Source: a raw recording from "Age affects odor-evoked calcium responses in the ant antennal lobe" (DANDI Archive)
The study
The authors image odour responses in the antennal lobe of living clonal raider ants (Ooceraea biroi) and ask whether odour coding differs between young, nurse-like ants (about two weeks old) and older, forager-like ants (about two months old). Five general odorants and two alarm pheromones are given at 3% or 48% in paraffin oil.

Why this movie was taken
It is one trial of many, not chosen for what it shows. The ant is a 61-day-old worker given 3% ethylpyrazine, a general odorant, triggered from 2.4 to 7.4 s. GCaMP6s reports calcium in Orco-positive olfactory sensory axons in the glomeruli. Right lobe, two-photon; up is lateral, right is anterior, though the picture may be rotated or mirrored. Top row: mean of 4 planes, 25-70 µm deep; bottom: 4 planes, 85-130 µm. Left: fluorescence, contrast set per row. Right: dF/F against the first 3 volumes (dark grey none, brighter a rise, black a fall). 40 volumes, 1.21 s apart, 0-47.18 s; 0.385 µm per pixel. Only 8 of 33 planes are used, so some glomeruli are missed. Planes are aligned in x and y only; depth shifts can cause flicker or mottling, and bleaching is uncorrected.

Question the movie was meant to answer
Does calcium in the antennal lobe change around the odour in this older ant, and if so where and when?

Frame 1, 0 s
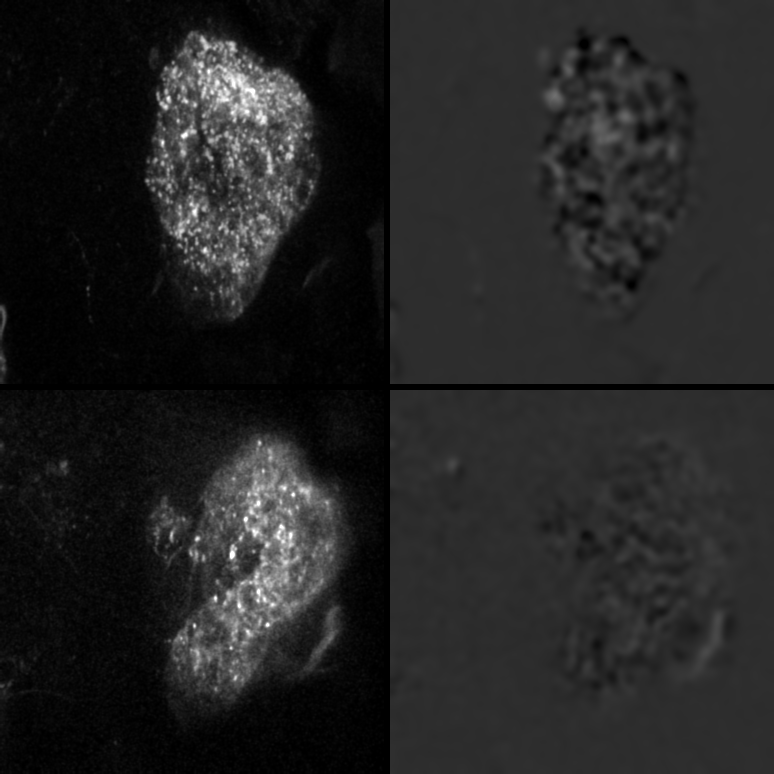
The antennal lobe is the ant's first odour-processing centre, and here we see the input side of it: axons of Orco-positive sensory neurons that run in from the antenna and end in glomeruli. Each neuron typically expresses one odorant receptor, which forms a cation channel with Orco, and in insects generally, neurons sharing a receptor converge on one glomerulus. Odour binding depolarises the neuron, spikes travel to its terminals, and calcium enters there to drive transmitter release onto projection neurons and local interneurons. GCaMP6s reports that calcium, with a decay slow enough to outlast the firing. Clonal raider ants have about 500 glomeruli, so the trial asks which of those sampled, if any, answer dilute ethylpyrazine in this forager-aged worker.

The odour is still 2.4 s away, so the lobe is at rest. Labelled axons fill the shallow and deep neuropil, densely studded with bright points, probably terminals and varicosities, while darker gaps mark tissue with few labelled axons. No glomerulus stands out as active: the dF/F is a fine mix of small rises and falls, stronger in the shallow planes, as slight tissue movement across such granular label would produce. This volume also belongs to its own baseline, so near-zero change is expected.

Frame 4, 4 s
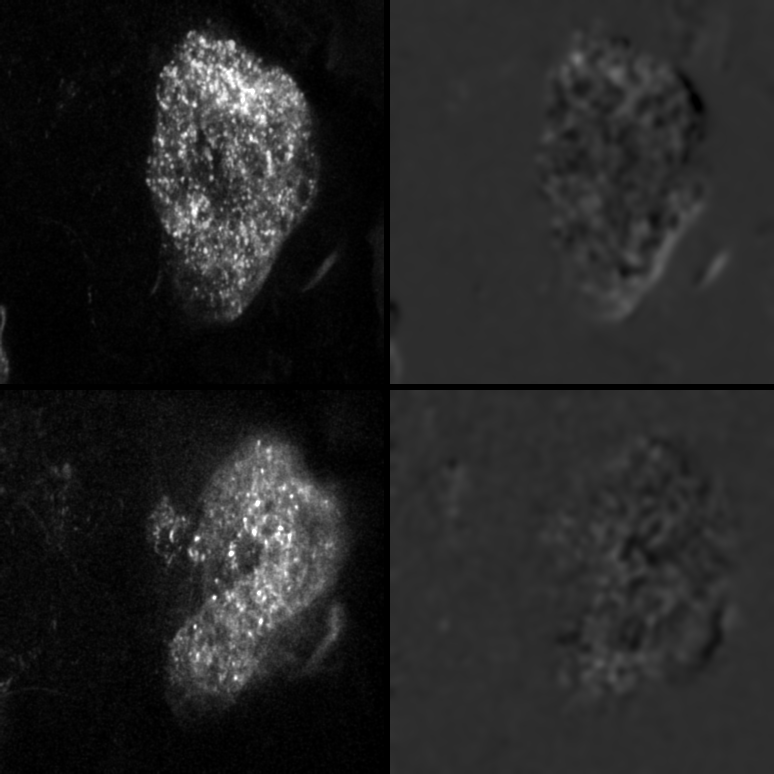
About 1.2 s after the odour trigger, the sensory axons show no convincing calcium response in these planes. If one receptor's neurons were firing together, their terminals should brighten as a compact, glomerulus-sized patch within the neuropil. Instead, the dF/F inside both depths stays a fine mix of rises and falls like the baseline mottling.

The clearest change lies at the lobe's border. In the shallow planes, one stretch of the edge (anteromedial, if the stated orientation holds) brightens as a thin rim while the edge farther lateral darkens, and a separate strand outside the lobe brightens too; in the deep planes the strand mainly darkens along one side. Such paired edges suggest the brain shifted or deformed slightly, perhaps through the ant's own muscle movement or haemolymph pumping, rather than axon firing.

Silence now does not rule out a response: odour must still travel to the antenna, GCaMP6s rises slowly, and a responding glomerulus could lie between the sampled planes.

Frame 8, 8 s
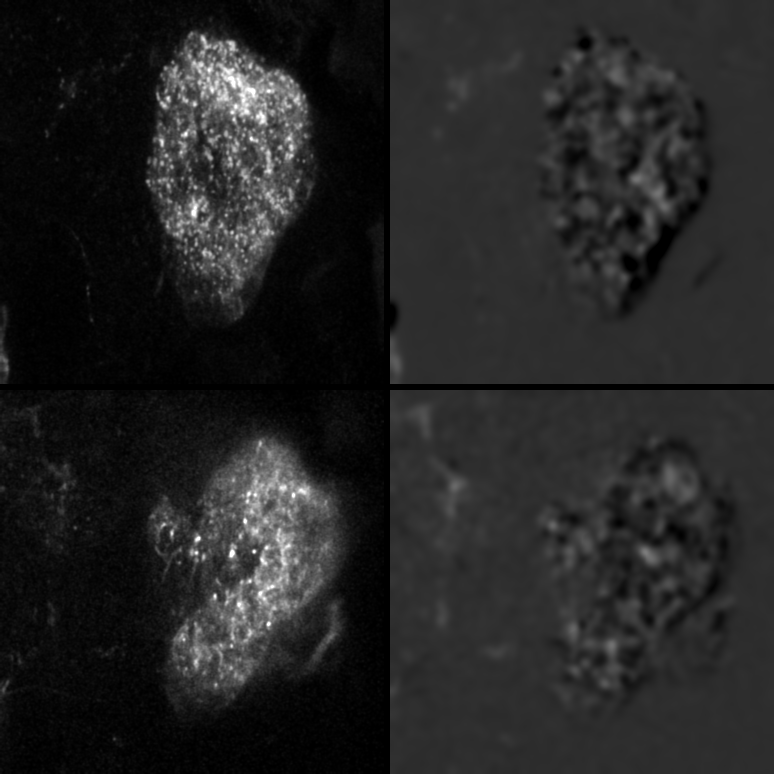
The sensory axons give no convincing odour response while ethylpyrazine is on. Through about 7 s both depths keep their shifting mix of small rises and falls, and no glomerulus-sized patch rises clearly above it.

The brain starts to drift in depth during the odour: fine processes outside the deep lobe come gradually into view from about 4 s, and by 7 s the strand beside the deep lobe has turned dark along one side. About 1 s after the odour ends the shallow planes follow abruptly. The anteromedial rim that brightened at 4 s is now strongly dark, the strand beside it has faded, and the deep neuropil shows a different set of fibres. This reversal supports the earlier reading of movement. A muscle contraction or haemolymph pulse could cause it; whether the odour triggered it cannot be told from one trial.

One compact, roughly glomerulus-sized rise of about 25% appears in the lateral part of the deep lobe in this same volume. It could be a late or odour-off calcium response, but newly exposed bright tissue would look the same. Real GCaMP6s signal should persist once the brain settles back.

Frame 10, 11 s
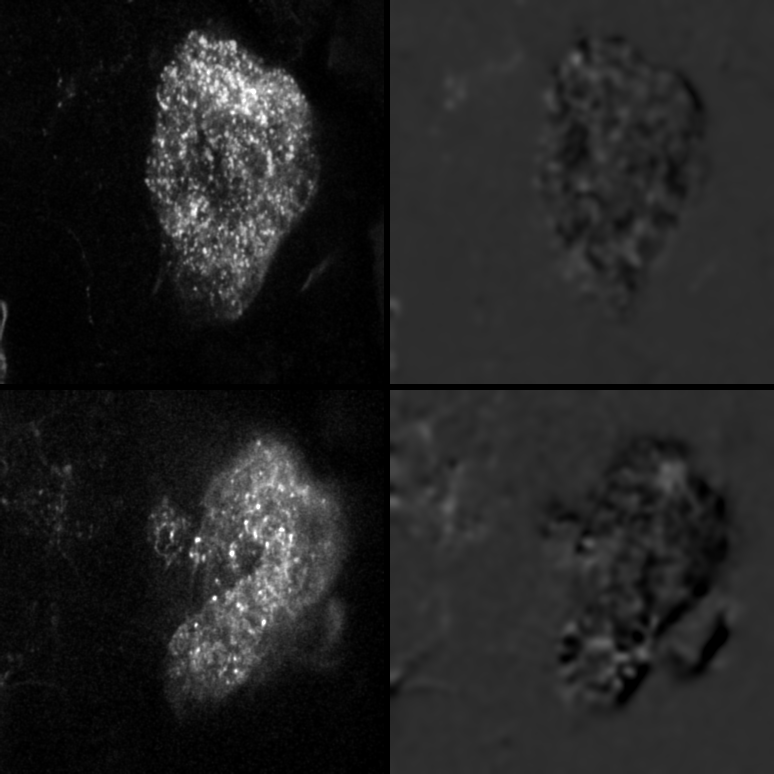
One small group of sensory axons, in the lateral deep lobe, may now be carrying a calcium signal that outlasts the odour. The core of the rise first noted at 8 s holds in the same part of the neuropil through 10 and 11 s at about 23-26% above baseline, while its softer surroundings fade and another deep bright spot from 8 s, nearer the lobe centre, disappears. Persistence in one place while neighbouring spots come and go is what calcium in a single glomerulus would give, so a weak, late response is more plausible than before. GCaMP6s decays over seconds, so a steady core also suggests that its axons are still firing.

Movement still competes with that reading. The shallow lobe has largely settled: its dark anteromedial rim is gone and the neighbouring strand is back. The deep lobe has not, for its anteromedial edge and adjoining strand are now strongly dark and its medial end is coarsely mottled. The brain is therefore probably deforming unevenly or shifting in depth. The shallow axons show no patch of rising calcium; their slight overall darkening could reflect depth or bleaching.

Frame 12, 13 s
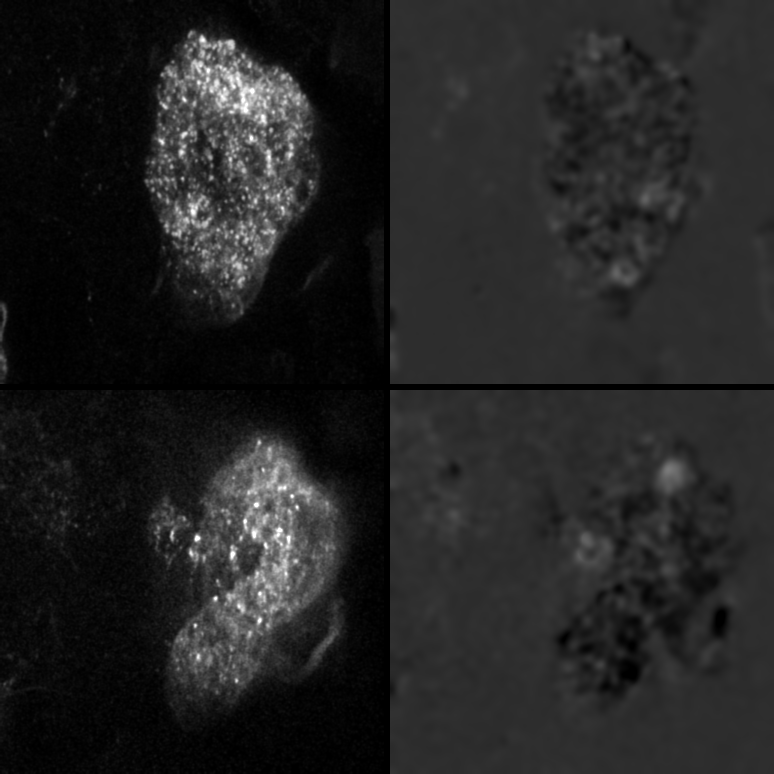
Axon terminals in one lateral deep glomerulus now probably carry raised calcium. The patch brightens and rounds up through 12 and 13 s, reaching about 37% above baseline, even as the dark deep rim recedes. Most of the surrounding deep neuropil has meanwhile returned close to its pre-odour pattern, so tissue displaced in depth explains this rise less well than local calcium does.

A second deep patch emerges at the posterior edge by 12 s and becomes a ring of bright points. At 13 s the shallow lobe shows a small ring near its medial end and a fainter patch on its anterior flank. Rings fit other insects, where sensory axons often end mainly in a glomerulus's outer layer, but these three sites are weak and have lasted only one or two volumes.

The lateral rise strengthens 5-6 s after the odour ended, which is late. Odour may reach the antenna well after the trigger: in an ant given a strong alarm pheromone in this study, compact deep rises also built up only several seconds after it. An off-response, spontaneous firing or calcium released from stores inside the terminals, as long odour pulses cause in flies (PMC3226658), could also explain it. The medial deep lobe darkens and the strand outside sharpens in the shallow planes, so depth is still shifting, and that could account for the one-volume shallow patches.

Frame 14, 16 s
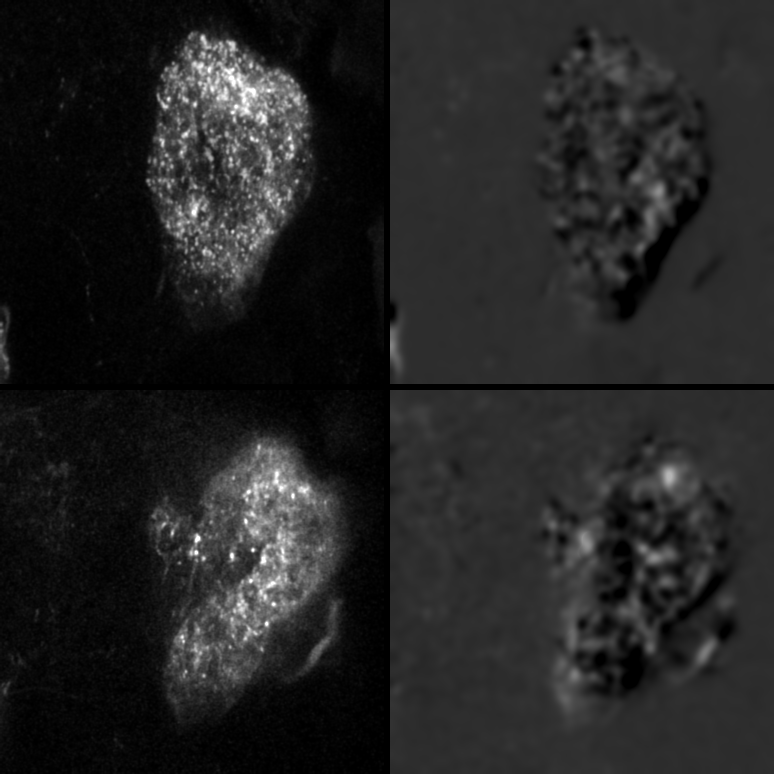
The lateral deep glomerulus remains the best candidate for real calcium in the sensory axons. Its rise is still present more than 8 s after the odour ended and nearly doubles at 16 s, from about 35% to 66%. That jump comes in the same volume as a new displacement, so part of it, including the smaller, brighter core, could be a bright terminal brought into the plane. The patch has nevertheless kept its place through different displacements, which shifted tissue alone would not easily do.

The posterior ring loses its shape at 15 s and condenses by 16 s into a bright spot, stronger than the ring was but standing where bright terminals were already visible. It may be activity or the same terminals in better focus. The shallow medial ring is gone by 15 s, and the anterior-flank patch fades, then reappears only amid the movement, so neither is convincing activity.

The shallow movement resembles that at 8 s: the anteromedial rim turns strongly dark again. The fine processes outside the deep lobe do not return with it, and a diffuse glow appears at the deep medial tip, so the deep planes now cut a different level. The ant probably makes a similar muscle contraction or haemolymph pulse, this time well after the odour.

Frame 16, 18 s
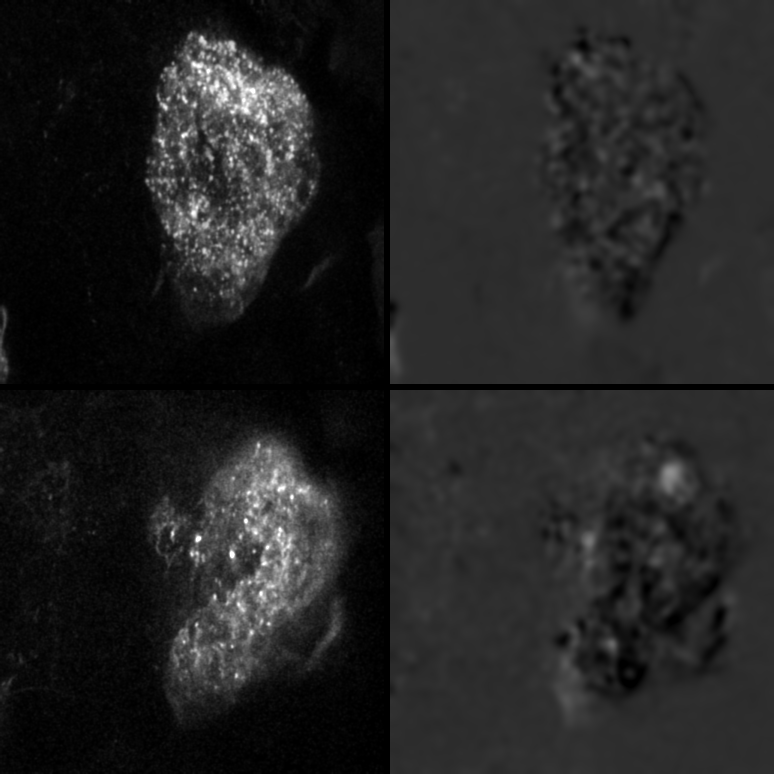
The sensory axons in the lateral deep glomerulus probably still carry raised calcium, now about 10 s after the odour ended. Their rise keeps its place through 17 and 18 s while the movement around it subsides: the shallow anteromedial rim loses most of its darkness, the neighbouring strand returns, and the mottling weakens at both depths. The patch dims only slightly and spreads into a softer, glomerulus-sized area, which counts against the single bright terminal I suggested at 16 s. One brief burst should have decayed by now, so the axons are probably still firing or have fired again, whether from lingering odour or spontaneously.

A lasting depth offset remains the main alternative, because the deep lobe has not fully settled: its anteromedial edge, adjoining strand and medial end stay dark. The posterior spot shrinks and fades beside a cluster of very bright points, so movement explains it at least as well. The shallow axons show no matching patch.

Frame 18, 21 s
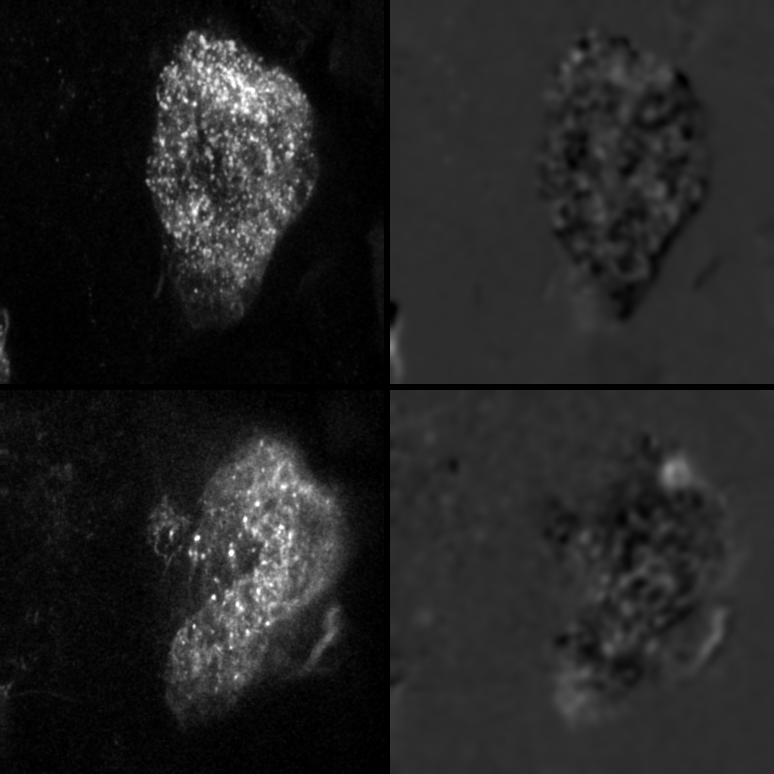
The sensory axons in the lateral deep glomerulus still show the movie's most persistent rise, now about 13 s after the odour ended, so sustained or repeated firing remains plausible. The patch survives another displacement, when the deep anteromedial edge and strand darken strongly at 19 s and the strand then turns bright at 21 s. However, it has become a compact disc nudged toward the lobe's border, and different fibres are now visible in the neuropil around it. The lobe's margin or deeper tissue moving into the planes could therefore supply some of the signal.

The depth shift itself is now clearer. The strand outside the lobe vanishes from the shallow planes just as it sharpens in the deep ones, as if it had moved deeper relative to the imaging planes. The posterior spot fades with this shift, consistent with movement. A diffuse rise at the deep medial tip probably is too, since it hugs the border. No matching patch forms in the shallow axons.

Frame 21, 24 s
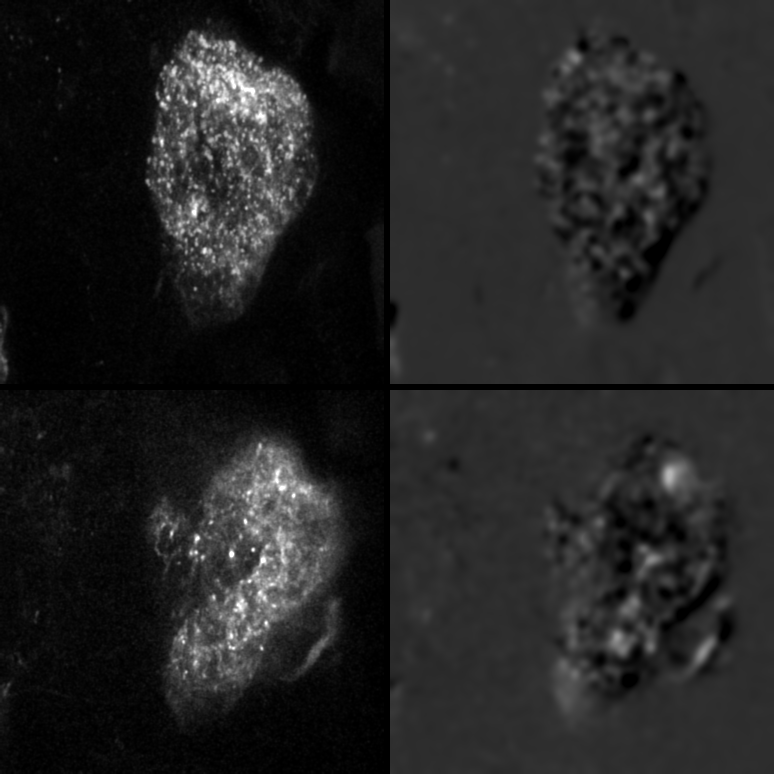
The sensory axons in the lateral deep glomerulus probably still hold raised calcium, now over 16 s after the odour ended. Their rise keeps its place from 21 to 24 s. It is also clear at 23 s, when the mottling elsewhere eases, and softens into a glomerulus-sized patch, so it does not depend on the movement peaks. GCaMP6s decay after one brief burst could not last this long, so firing would have to be sustained or repeated. A lasting depth offset is still possible, since the deep medial tip stays bright and the anteromedial edge dark throughout.

The brain shifts again at 24 s: both anteromedial rims darken, the deep strand shows paired bright and dark sides, and mottling coarsens. The lateral patch's brighter core may partly reflect this shift. New rises in the central and medial deep lobe probably do too; a fainter medial one at 22 s vanished by 23 s. The shallow axons show no lasting patch.

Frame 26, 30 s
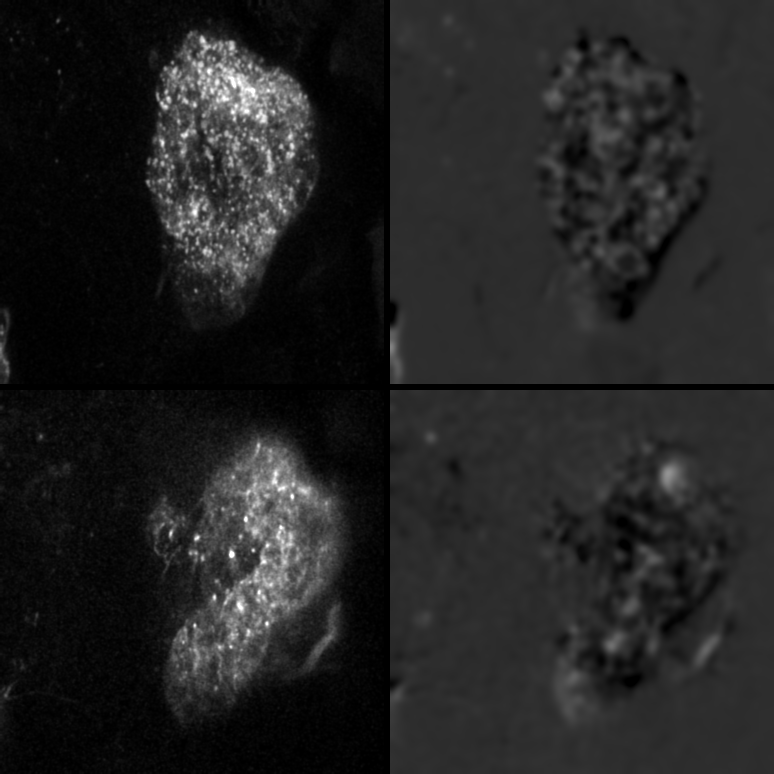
The sensory axons in the lateral deep glomerulus probably still hold raised calcium nearly 23 s after the odour ended. Their rise sits on an uneven plateau of roughly 40-60% rather than decaying or building steadily. It dips at 28 s, when the shallow lobe is calmest, and strengthens at 29 s as both anteromedial edges darken and the deep mottling coarsens, so movement probably adds to it. It does not depend on movement, however: at 30 s, when the deep neuropil has settled back closer to its starting pattern, the rise is still about 50%. A lasting depth offset remains the main alternative, because the diffuse rise at the deep medial tip lasts just as long, as a lobe that stayed displaced would show.

I blamed the 24 s shift for the medial deep rise, but a weaker version lasts to 30 s, so it is no brief jolt; a standing offset or weak calcium could explain it. The brain keeps moving and partly settling: the shallow rim recovers by 27 s while the strand reappears, then darkens again. At 30 s, a faint ring near the shallow medial end recalls the one at 13 s, but amid this movement it is not convincing activity.

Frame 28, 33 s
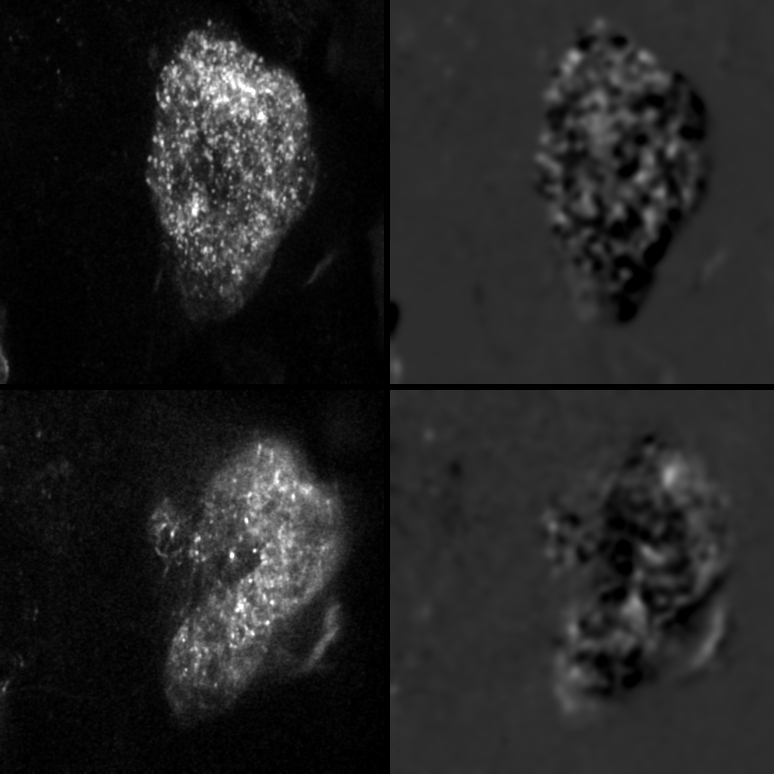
The antennal lobe is deforming again, yet the sensory axons in the lateral deep glomerulus keep their rise about 25 s after the odour ended. The rise is compact and bright at 31 s, and at 33 s its core keeps nearly the same brightness and width, while a broad, faint brightening appears beside it along the anterolateral margin. Axons of one glomerulus would not normally spread signal along a border like this, so the margin is probably tissue sliding into the planes. Some of that tissue may add to the patch, but the steady core shows that the border effect does not replace it.

This displacement differs from earlier ones. The strand returns to the shallow planes while the shallow anteromedial rim stays dark, and darkening extends to the anterior edge as mottling coarsens. Previously strand and rim tended to recover together, so the brain is probably now tilting or being squeezed, perhaps by muscle contraction, rather than only moving in depth. The faint shallow ring breaks up by 31 s, and a wedge-shaped central deep rise at 33 s appears with the movement, so neither is convincing activity.

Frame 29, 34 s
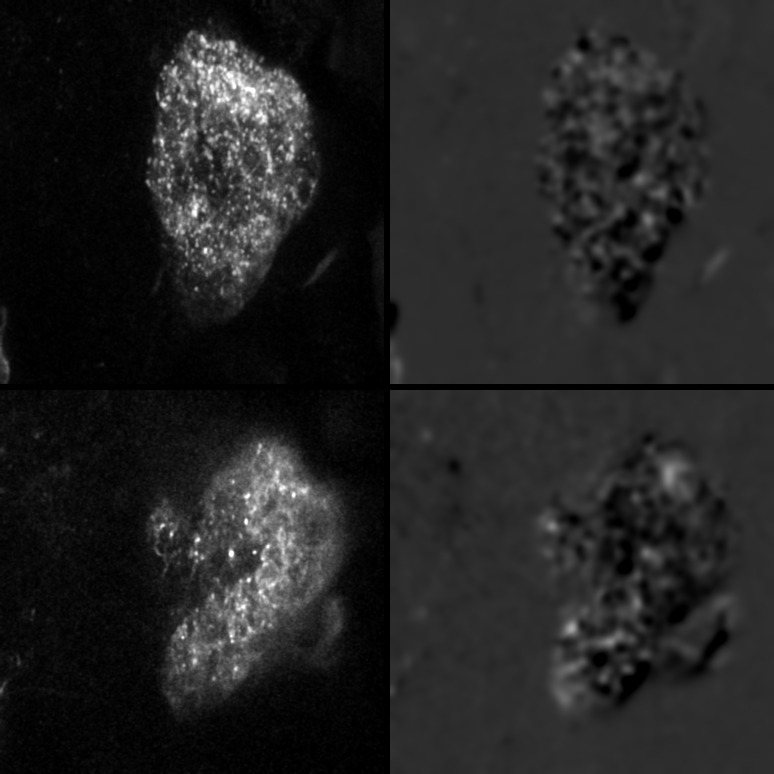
The brain is partly springing back from the 33 s displacement, and the sensory axons in the lateral deep glomerulus keep a local rise of nearly 50%, now about 27 s after the odour ended. The faint brightening along the anterolateral margin has gone while the patch stays, softer and roughly glomerulus-sized, so the two are separate. Sustained firing is still possible, but the deep medial tip also stays bright, as a lasting depth offset would predict.

The recovery is uneven. The shallow anteromedial rim lightens only in part, and the medial end stays dark. The strand remains visible in the shallow planes but blurs into a faint loop in the deep ones, where its former position turns dark, so it has probably moved shallower again. The central deep wedge weakens within one volume, which fits movement. New bright points near the posterior medial edge appear amid coarse mottling, and the shallow axons form no lasting patch.

